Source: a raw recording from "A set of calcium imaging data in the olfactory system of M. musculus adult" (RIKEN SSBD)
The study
In vivo two-photon GCaMP imaging at several stages of the adult mouse olfactory system, comparing activity during nasal airflow (natural breathing, artificial sniffing or continuous flow) and during odors at several dilutions.

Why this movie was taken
It is one recording of many, from a benzaldehyde series with periodic and continuous airflow versions; this is the periodic one, with one artificial sniff per 0.6 s (inferred). Odor and 1:100000 dilution are read from the file label. The field is olfactory bulb, mitral/tufted cells, inferred to be dendrites in glomeruli. GCaMP (variant and genotype not recorded) brightens when calcium rises. Both panels show the same 509 x 24 µm strip. Top: gray fluorescence, lightly smoothed. Bottom: dF/F against the mean of 41-46 s, blurred by 4 µm; black no change, red +30%, yellow +80%, white +150% or more, blue -25%, cyan -50%. There are 188 frames, 0.106 s apart, each the mean of 3 scans, covering 41.0-60.8 s of a 315 s recording. First odor onset, of six, is inferred at about 48 s; no stimulus or breathing trace exists. Motion and bleaching are uncorrected and detector offset is not subtracted. The excerpt was not chosen for its content and may be uneventful.

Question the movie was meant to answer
Does fluorescence along the strip change with the airflow cycle or around the inferred odor time, and if so where, when and in which direction?

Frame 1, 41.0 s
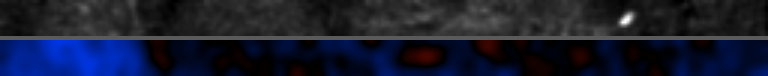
The strip probably crosses several olfactory bulb glomeruli, where sensory axons carrying one receptor type excite the apical dendrites of mitral and tufted cells. Air drawn through the nose brings odorant to the sensory neurons, and in other work many of their axon terminals also follow plain airflow (PMC7378796). Their glutamate depolarizes the dendrites, calcium enters through NMDA receptors and voltage-gated channels, and GCaMP brightens. Periglomerular and short-axon cells restrain this drive, so input can also lower calcium. Here one artificial sniff about every 0.6 s tests whether the dendrites follow airflow, before very dilute benzaldehyde arrives near 48 s.

In this pre-odor moment, the dendrites filling roughly the last 95 µm at one end of the strip share a low-calcium state, nearly 20% below their own 41-46 s mean. The dip stops abruptly at a dim gap in the resting fluorescence, and its width fits one glomerulus, so these dendrites are probably driven together, caught in a trough between sniffs or between slower bursts. Beyond the gap, the neuropil sits near baseline, with small weak patches that may be noise. The very bright compact body farther along shows no matching calcium change. One frame cannot show whether the trough follows the sniff.

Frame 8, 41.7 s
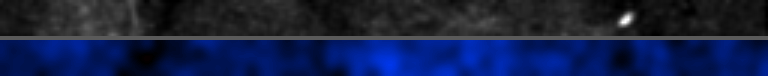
The dendrites in the end territory complete one fast calcium cycle, close to the 0.6 s sniff period. They stay low through 41.1 s, jump to about 13% above their mean at 41.2 s, peak just over 20% above it at 41.3 s, then fall to a second trough, about 20% below, at 41.6 s. This favors the earlier idea of a between-sniff trough over a slower burst, although one cycle cannot establish locking.

The neuropil in the far half also cycles, but later: it is still low at 41.2 s, peaks near 14% at 41.4 s, is still raised at 41.5 s and is lowest at 41.7 s. The territory between them changes only weakly. The lag of about one frame probably reflects glomeruli receiving airflow-driven input at different latencies, shaped by local inhibition; in other work, the preferred sniff phase of receptor-axon input differs among glomeruli (PMC7378796). Tissue movement could contribute, but the steady compact body and the staggered timing argue against a single shared shift.

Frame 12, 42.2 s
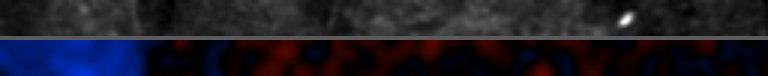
The end glomerulus repeats its calcium cycle on the sniff schedule. Its dendrites jump from about 9% below their mean at 41.7 s to roughly 17% above it at 41.8 s, stay there at 42.0 s, pass near the mean at 42.1 s and are about 13% low and still falling at 42.2 s. The rise comes about 0.6 s after the previous one and the fall follows on the same schedule, which strengthens the case for airflow locking before odor. The one-frame rise probably reflects synchronous receptor-axon input, and the fall its end plus local inhibition.

The rest follows later and more weakly: the middle territory rises to about 8% at 42.0 s, while the far half rises from 42.0 s, peaks near 8% at 42.1 s and is back near its mean as the end glomerulus sinks toward its trough. The earlier lag therefore recurs, and the middle territory now cycles visibly too. The compact body again barely changes. The fall is quick for many GCaMP variants, so small sniff-linked tissue movement may still contribute.

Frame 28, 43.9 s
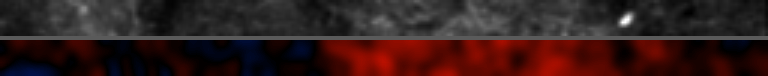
Three glomerular territories now behave as separate units, still before odor. The end glomerulus peaks about 20% above its mean at 42.5 and 43.1 s and a little less at 43.6 s, with troughs of similar depth at 42.9 and 43.4 s, as a 0.6 s sniff rhythm predicts. The far half is raised about 10% at 42.7 and 43.3 s and 15% at 43.9 s, extending its earlier 42.1 s peak at the same spacing, and is about 10% low at 43.0 and 43.5 s. The two are therefore opposite in sign at 43.0 and 43.3 s, which a uniform brightness change cannot produce; differing input latency and local inhibition probably can.

The middle dendrites rise and fall with the far half until 43.6 s. Then, at 43.8-43.9 s, the far half reaches about 15% above its mean while the middle stays at or slightly below baseline, with the change beginning at the dim gap between them. These are probably different glomeruli, whose responses vary from sniff to sniff. The joint dip at 43.5 s may be overlapping troughs, or partly tissue movement.

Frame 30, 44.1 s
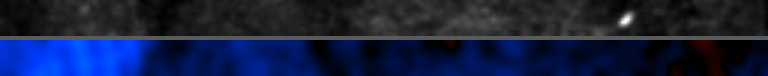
All three glomerular territories fall toward a calcium trough, but in sequence. The end glomerulus goes first: its dendrites drop from near their mean at 43.9 s to about 15% below it at 44.0 s and 25% below at 44.1 s. That is four 0.6 s cycles after the trough near 41.6 s, so the sniff rhythm holds. The far half is still raised at 44.0 s and slips slightly below its mean only at 44.1 s, repeating its lag.

The middle dendrites now fall with the end glomerulus, a frame before the far half. This weakens the earlier pairing of middle with far half and suggests separately timed input. Fading receptor-axon drive, calcium clearance and local inhibition probably produce the falls. The end glomerulus dims without its small bright spot shifting sideways, which argues against lateral movement; a focus shift could still exaggerate so fast a drop.

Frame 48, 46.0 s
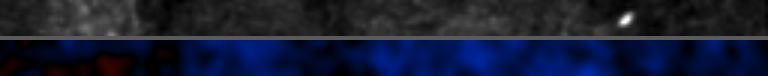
The glomeruli keep cycling with the sniff, still before odor. Dendrites of the end glomerulus and far half are raised near 44.4, 45.0 and 45.7 s and low at 44.7 and 45.3 s, extending the 0.6 s rhythm. The end glomerulus keeps its full swing, from about 22% below its mean at 45.2 and 45.9 s to about 20% above it at 45.6 s, so its airflow drive is not weakening. At 46.0 s it is back near its mean, close to its predicted rise, while the far half remains low, so their lag persists.

The middle dendrites peak about 12% above their mean at 44.5-44.6 s and stay raised at 44.7 s, within their dim borders, while both neighbors are low. This supports a separate glomerulus, probably with more prolonged input or weaker inhibition at that moment. They then sink about 9% low by 45.9 s, a drift slower than one sniff. The compact body stays near zero at 44.7 s amid dimmed neuropil, which argues against a change in laser or detector gain. Small focus shifts could still contribute to the shared rises and falls.

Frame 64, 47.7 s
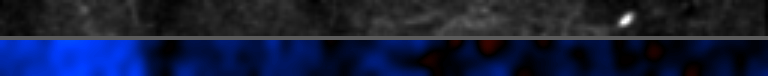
The glomeruli are still cycling with airflow, just before the inferred odor. The end glomerulus reaches full troughs, 20-23% below its mean, at 46.5 and 47.7 s. These come four and six sniff cycles after the 44.1 s trough. Between them its dendrites reach about 20% above their mean at 47.4 s, so receptor-axon drive remains steady from sniff to sniff.

The middle dendrites again act as a separate unit. At 46.3 s they are slightly low while the far half, starting at the dim gap, is raised. At 46.5 s they sit near their mean while both neighbors are low, as at 44.7 s. Differing input latency and local inhibition probably produce this. At 46.3 s the far half is raised mainly at its two ends, so it may hold more than one glomerulus.

All territories are raised at 46.8 s and low at 47.1 s, so focus movement may add to those swings, though the compact body stays within a few percent of its mean. No lasting calcium shift precedes odor.

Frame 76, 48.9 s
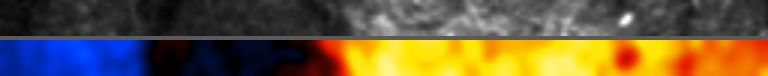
The far-half glomeruli now respond strongly, probably to the first benzaldehyde reaching the nose. Their dendrites cycle weakly through 48.7 s, then climb to roughly 80-100% above their mean by 48.9 s, far beyond any earlier sniff swing. Synchronous input from benzaldehyde-sensitive receptor axons probably recruits many dendrites at once. The far half was low at 48.3 s, one sniff earlier in the same phase, so this is not an ordinary airflow peak; delivery delay or slow receptor activation at this dilution could explain the lateness.

The response stops sharply at the dim gap: the middle dendrites stay near their mean, and the end glomerulus, raised at 47.9 and 48.5 s, falls to its usual trough. Such selectivity, with structures in place, argues against movement or gain change. Beyond the compact body the rise is weaker, supporting more than one glomerulus there. The body itself rises far less, perhaps partly from blurred neuropil signal. Whether this repeats with each sniff is still open.

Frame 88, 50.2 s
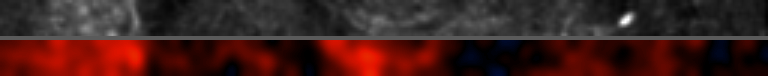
The benzaldehyde response comes in two bursts, then collapses. The far-half dendrites peak 135-145% above their mean at 49.2 s, dip to 60-90% at 49.5 s, and peak again at about 120-145% at 49.7 s, so excitation returns before calcium has cleared. The spacing fits the sniff, but in a recording of the same strip under continuous airflow the odor response also has two peaks about 0.6 s apart, so pulsed odor delivery may set it instead. By 50.2 s most of this territory is near its mean, although it was about 100% up one sniff earlier; input has probably dropped sharply, helped by inhibition or adaptation. Part of the neuropil next to the dim gap stays about 20-30% up.

The middle dendrites now join weakly, at 25-40%, about a frame after each far-half peak. Their rise is strongest well inside their own territory, so it is probably not only stray light from their neighbor.

The end glomerulus still cycles, but in a reduced range below its mean: about 10% low at its expected peaks near 49.2 and 49.7 s and nearly 30% low at 49.5 and 50.0 s. It then jumps to about 20% above its mean at 50.2 s as the far half falls. Short-axon and periglomerular inhibition probably suppresses it, though reduced receptor input is possible.

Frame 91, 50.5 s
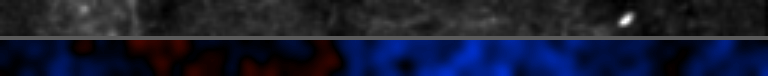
The far-half glomeruli have swung from odor excitation to suppression. Their dendrites pass below their mean from 50.3 s, first in the middle of the territory and last beside the dim gap, where the leftover response is gone by 50.4 s. By 50.5 s the territory is about 10% below its mean, 15% in places, although the 49.2 and 49.7 s peaks predict another near 50.3 s. This sniff therefore fails to raise calcium. Lingering inhibition recruited by the odor burst, or adapted receptor axons, probably explains this better than odor leaving alone, which should restore the ordinary airflow peak.

The end glomerulus peaks on schedule at 50.3 s, 30% above its mean against the usual 20% or so, then falls slightly below it by 50.5 s. This supports restored airflow drive, with the extra height probably a release from inhibition. The middle dendrites stay slightly raised up to 50.4 s, then settle near their mean. Such opposed states, with structures in place, argue against movement.

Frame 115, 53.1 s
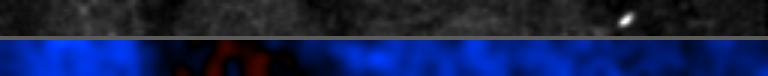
The far-half glomeruli stay suppressed for several sniffs after their odor burst, while the end glomerulus returns to strong airflow cycling. Its dendrites reach roughly 25% above their mean at 51.0 and 52.6 s and fall nearly 20% below it at 51.8 and 53.1 s, fitting the pre-odor 0.6 s schedule. Airflow drive therefore continues, and its own suppression has lifted.

The main far-half neuropil remains about 15% below its mean at 51.0 s, where an airflow peak is due. Its next peak, at 51.6 s, reaches only about 10% below the mean before sinking to 15% low at 51.8 s, and the peaks near 52.2 and 52.9 s just regain the mean. The airflow ripple thus returns on a lowered baseline that lifts sniff by sniff. Lingering inhibition or adapted receptor axons probably explain this; the lows at 51.8 and 53.1 s are partly ordinary troughs. The farthest neuropil, well beyond the compact body, is raised at 51.8 and 52.2 s, strengthening the case for a separate glomerulus there, which recovers sooner.

The middle dendrites lose their odor-time elevation by about 51.1 s. They are raised about 10% at 52.9 s and sit near their mean at 53.1 s while both neighbors are low, again acting separately.

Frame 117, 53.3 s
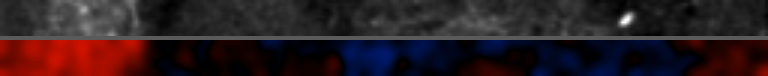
The end glomerulus fires its next airflow response on schedule. Its dendrites jump from about 20% below their mean at 53.1 s to roughly 12% above it at 53.2 s, and just over 20% above at 53.3 s. The rise comes twenty 0.6 s cycles after the one at 41.2 s, so the odor episode has not visibly shifted its timing. Synchronous receptor-axon input probably drives the jump.

The far-half dendrites again follow later: the main neuropil is still about 13% low at 53.2 s and only then climbs, patchily, to near its mean. The 53.1 s low was therefore at least partly an ordinary trough. Whether post-odor suppression still limits this sniff depends on how high the dendrites climb next. The farthest neuropil is already slightly raised at 53.2 s, a frame ahead on this sniff, which again suggests a separate glomerulus; before odor it had no consistent lead.

The middle dendrites stay near their mean throughout, so a shared brightness or focus change explains little of this.

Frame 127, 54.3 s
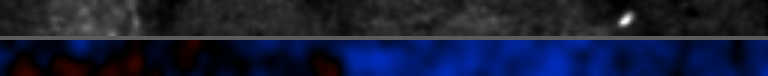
The far-half glomeruli regain their airflow response, answering the question left at 53.3 s. Their main dendrites climb about 8% above their mean at 53.4-53.5 s, fall below it at 53.6-53.8 s, rise again to about 7% at 54.0 s and drop about 12% low at 54.3 s. These swings nearly match those before odor, so inhibition or receptor adaptation after the burst has probably worn off, roughly five sniffs after suppression began at 50.3 s.

The end glomerulus keeps leading: it is low at 53.6 s, about 20% up at 53.8-53.9 s and below its mean again by 54.1 s, opposite in sign to the far half at 53.8 and 54.1 s. The pre-odor lag has therefore returned. The middle dendrites swing weakly with the end glomerulus, supporting separate timing from the far half. The farthest neuropil never rises above its mean on the 54.0 s sniff while the main far half does, so its input can fail on a given sniff.

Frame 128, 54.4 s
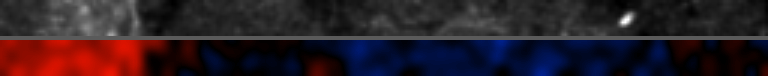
The end glomerulus fires its next airflow response, right on the sniff schedule. Its dendrites step from near their mean at 54.3 s to roughly 23% above it at 54.4 s, one cycle after the 53.8 s rise and 22 cycles after the rise at 41.2 s. The whole territory rises together within one frame and stops at its dim border, as expected if synchronous receptor-axon input reaches one glomerulus. Its small bright spot and the dark patch beside it brighten almost in place, which argues against lateral movement, though not against a focus shift.

The main far-half dendrites have come only halfway out of their trough, from about 12% to 5% below their mean, so the end glomerulus leads again. The farthest neuropil has already climbed from below its mean to just above it, as at 53.2 s, which again sets it apart from the main far half, although it has no lead on other sniffs. The middle dendrites remain near their mean, with only weak patches raised.

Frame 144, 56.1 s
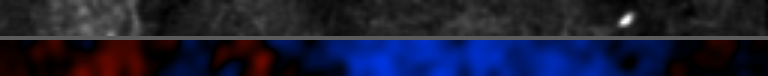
Airflow cycling continues after the odor episode, and the farthest glomerulus now has its largest event outside the odor response. Its dendrites, well beyond the compact body, are near or below their mean at 54.8-55.3 s and barely raised at 55.6 s. They climb to 13% at 55.7 s, stay about 20% up within a clear border at 55.8-55.9 s, and are near baseline by 56.1 s. The main far half is only weakly raised at 55.8 s and opposite in sign at 55.3 s, supporting separate input. The ordinary airflow ripple there is only about 6%, so this probably reflects stronger receptor input or weaker inhibition at that moment, or spontaneous network activity.

The end glomerulus keeps its schedule, about 20% up at 55.1 and 55.7 s, 18% low at 54.8 s and below its mean at 55.3 s. The main far half again peaks later, near 10% at 55.2-55.3 s, and is about 15% low at 56.1 s. The middle dendrites stay slightly low from 54.8 to 55.6 s, probably reflecting weaker drive or more inhibition, then recover patchily.

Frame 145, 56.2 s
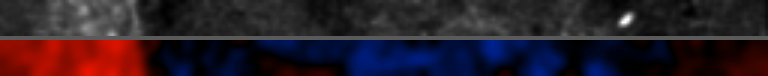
The end glomerulus fires its next airflow response on time. Its dendrites rise from near their mean at 56.1 s, when only the part toward its dim border was slightly raised, to about 23% above it across the whole territory at 56.2 s. This comes three sniffs after the 54.4 s rise and 25 after the one at 41.2 s, so the rhythm still holds about six seconds after the odor response collapsed. Receptor axons probably excite the dendrites nearly together. Fine structures brighten in place, which argues against sideways movement, though not against a focus shift.

The main far-half dendrites are still leaving their trough, from about 15% to roughly 6% below their mean, so the lag persists. The farthest neuropil, just above its mean, is less deeply modulated on this sniff. The middle dendrites lose most of the raised patch seen at 56.1 s, so that patchy recovery was brief or noise.

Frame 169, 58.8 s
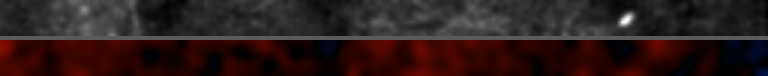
The glomeruli stay in airflow cycling, with no second odor-sized response. Dendrites of the end glomerulus fall about 20% below their mean at 56.7 s, are about 17% above it at 57.5 s, are nearly 20% low again at 58.4-58.5 s and weakly raised by 58.8 s, as the 0.6 s rhythm predicts. Its receptor-axon drive therefore seems unaltered.

The main far half still lags: at 57.9 s it is 10-15% low while the end glomerulus is back near its mean, and it is raised about 7% at 58.8 s.

The farthest dendrites have another large event, nearly 20% up at 58.3 s and still raised at 58.4 s with the end glomerulus in its trough; by 58.8 s they are at their mean while the others are raised. The middle dendrites rise about 12% at the same 58.3 s. Both territories thus respond strongly only on occasional sniffs, probably from variable input or inhibition.

All territories dip at 56.7 s, so focus movement may contribute, although the compact body stays near its mean.

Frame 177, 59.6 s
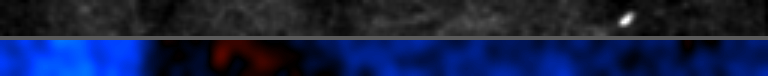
The glomeruli run through another airflow cycle. The end dendrites bottom out about 23% below their mean at 59.0 s, are already rising at 59.1 s, reach roughly 13% above it at 59.2 s, thirty sniffs after the rise at 41.2 s, and are about 25% low by 59.6 s. Their airflow timing is still intact, though this peak is lower than most.

The middle dendrites follow one frame later, reaching about 12% above their mean at 59.3 s and stopping at the dim gap while the far half is only near its mean. They then fade over the next few frames. Somewhat stronger receptor-axon input or weaker inhibition could explain this. The peak only equals the middle's rises at 44.5, 48.6 and 58.3 s and is about a third of its odor-time rise, so that earlier response stands out from ordinary activity.

The main far half is still low at 59.2 s, peaks near 8% at 59.4 s and is about 11% low again at 59.6 s, keeping its lag. The dip shared by nearly all territories at 59.1 s may include focus movement.

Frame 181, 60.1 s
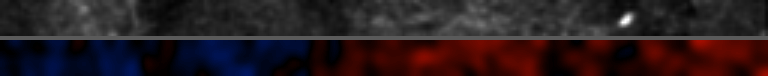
The glomeruli pass through one full airflow response, and its staggered order shows clearly. The end dendrites recover from about 25% below their mean at 59.6 s to near it at 59.7 s, reach about 20% above at 59.8 s, stay raised at 60.0 s and dip slightly below by 60.1 s. The rise falls 31 sniffs after the one at 41.2 s. The main far-half dendrites are still about 12% low at 59.7 s, cross their mean between 59.8 and 60.0 s and are about 8% up at 60.1 s. Their lag of one to two frames probably reflects later receptor-axon input or early local inhibition.

The middle dendrites barely respond to this sniff, staying within a few percent of their mean and slightly low by 60.0 s while both neighbors are raised. Their 59.3 s rise was therefore not repeated, and focus or gain change cannot easily explain a response confined to the neighbors.

The farthest dendrites rise to about 10% with the main far half this time, so they have no consistent lead.

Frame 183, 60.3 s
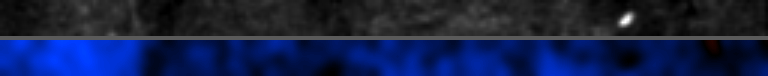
The glomeruli lose calcium in sequence, ending the sniff that peaked at 59.8-60.0 s. The end dendrites fall first, from slightly below their mean at 60.1 s to nearly 20% below it at 60.2 s, and reach just over 20% below at 60.3 s. This trough comes one sniff after the 59.6 s low and 31 after the one near 41.6 s, so airflow timing holds to this point. 

The main far-half dendrites are patchy around their mean at 60.2 s and about 11% low only at 60.3 s, one sniff after their 59.7 s low. Their lag therefore covers the fall as well as the rise, as expected if receptor-axon input both starts and stops later there. The farthest dendrites sink less, to just below their mean.

The middle dendrites, having barely responded to this sniff, deepen only slightly, to about 8% low. The compact body stays near its mean, arguing against gain change, but a focus shift could add to so fast and widespread a dip.

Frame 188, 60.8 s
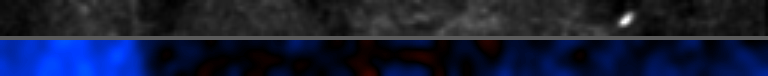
The glomeruli complete one last full airflow response, again in staggered order. Receptor-axon input probably drives the end dendrites from about 20% below their mean at 60.3 s to 12% above at 60.4 s and nearly 20% at 60.5 s. They are low again by 60.7 s and about 23% down at 60.8 s, with rise and trough both 32 sniffs after those at 41.2 and 41.6 s.

The main far-half dendrites are still about 9% low at 60.4 s, peak near 7% up at 60.6-60.7 s and return near their mean as the end glomerulus reaches its trough. At 60.7 s the two have opposite signs, which a shared focus or gain change cannot easily produce. The farthest dendrites start about one frame before the main far half on this sniff.

The middle dendrites fail to rise with a second sniff, staying 6-9% low before drifting to their mean. Weak input or stronger inhibition could do this, but they also drift this much in a recording with continuous airflow, so the sniff need not be the cause. Airflow drive thus persists throughout, while the large odor excitation was brief and mainly confined to the far half.

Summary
The strip probably crosses several olfactory bulb glomeruli, where receptor axons drive mitral and tufted cell dendrites and local interneurons restrain them. From 41.0 s the dendrites of the end glomerulus cycled every 0.6 s, swinging about 20-25% to either side of their mean. The main far-half dendrites swung about 10% and followed roughly 0.1 s later. The middle dendrites, and those at the farthest end, followed airflow weakly and had irregular events of their own.

By 48.9 s, soon after the inferred odor onset, far-half calcium rose 80-90%. It peaked near 140% at 49.2 s and 120-145% at 49.7 s. The middle dendrites joined weakly (up to 40%), while the end glomerulus stayed below its mean until it rebounded at 50.2-50.3 s. The far half then fell 10-15% below its mean and regained airflow peaks by 53.4 s; lingering inhibition or receptor adaptation could explain this. Cycling continued to 60.8 s, with end-glomerulus timing unchanged.

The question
Yes, fluorescence changes both with the airflow cycle and around the inferred odor time, but the movie answers only partly because there is no stimulus or breathing trace. The 0.6 s rhythm is clearest in the end glomerulus: it rises at 41.2, 41.8, 54.4, 56.2 and 60.4 s and is low at 41.0, 53.1 and 60.8 s. The far half cycles later and less strongly. In a recording of the same strip with continuous airflow this rhythm is absent (about 1% in the end glomerulus against 21% here), so it depends on the air pulses. Around odor, the far half rises strongly (48.9-50.0 s), then dips (50.3 to about 53 s); the middle rises weakly; the end glomerulus is suppressed (about 49.2-50.1 s), then rebounds. Under continuous airflow the odor response has the same directions and also two peaks about 0.6 s apart, so the double peak may reflect pulsed odor delivery rather than sniffs. Opposed signs, negligible sideways movement and a nearly steady compact body argue against a shared artifact, but pulse-linked focus shifts are not fully excluded, and this excerpt holds one odor presentation.

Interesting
1. The end glomerulus leads the main far half by about 0.1 s on average, before and after odor, including at 60.4-60.7 s. This could mean different receptor latencies or early local inhibition. I am confident of the order, less of the cause. Test: unaveraged scans aligned to recorded airflow, with axon imaging, across flow rates.

2. The end glomerulus is suppressed during the far-half burst and rebounds as it collapses. The far half then stays low for about five sniffs. A smaller end suppression and rebound, and a far-half dip, also follow odor under continuous airflow, so they do not need sniff pulses. This suggests lateral inhibition between glomeruli, as short-axon cells provide in other work (PMC7304284), then lingering inhibition or adaptation within one. I am fairly sure of the pattern, but not of the mechanism. Test: the other five odor onsets, receptor-axon imaging, and silencing of short-axon and periglomerular cells.

3. The middle and farthest dendrites have occasional events (middle about 12% at 44.5, 58.3 and 59.3 s; farthest about 20% at 55.8 and 58.3 s) that most sniffs do not evoke. The middle fluctuates as much under continuous airflow, so this may be spontaneous or feedback-driven activity rather than sniff-by-sniff gating. I have low confidence in the cause, since the signals are weak. Test: many sniffs with a calcium-insensitive reference dye and volumetric imaging.

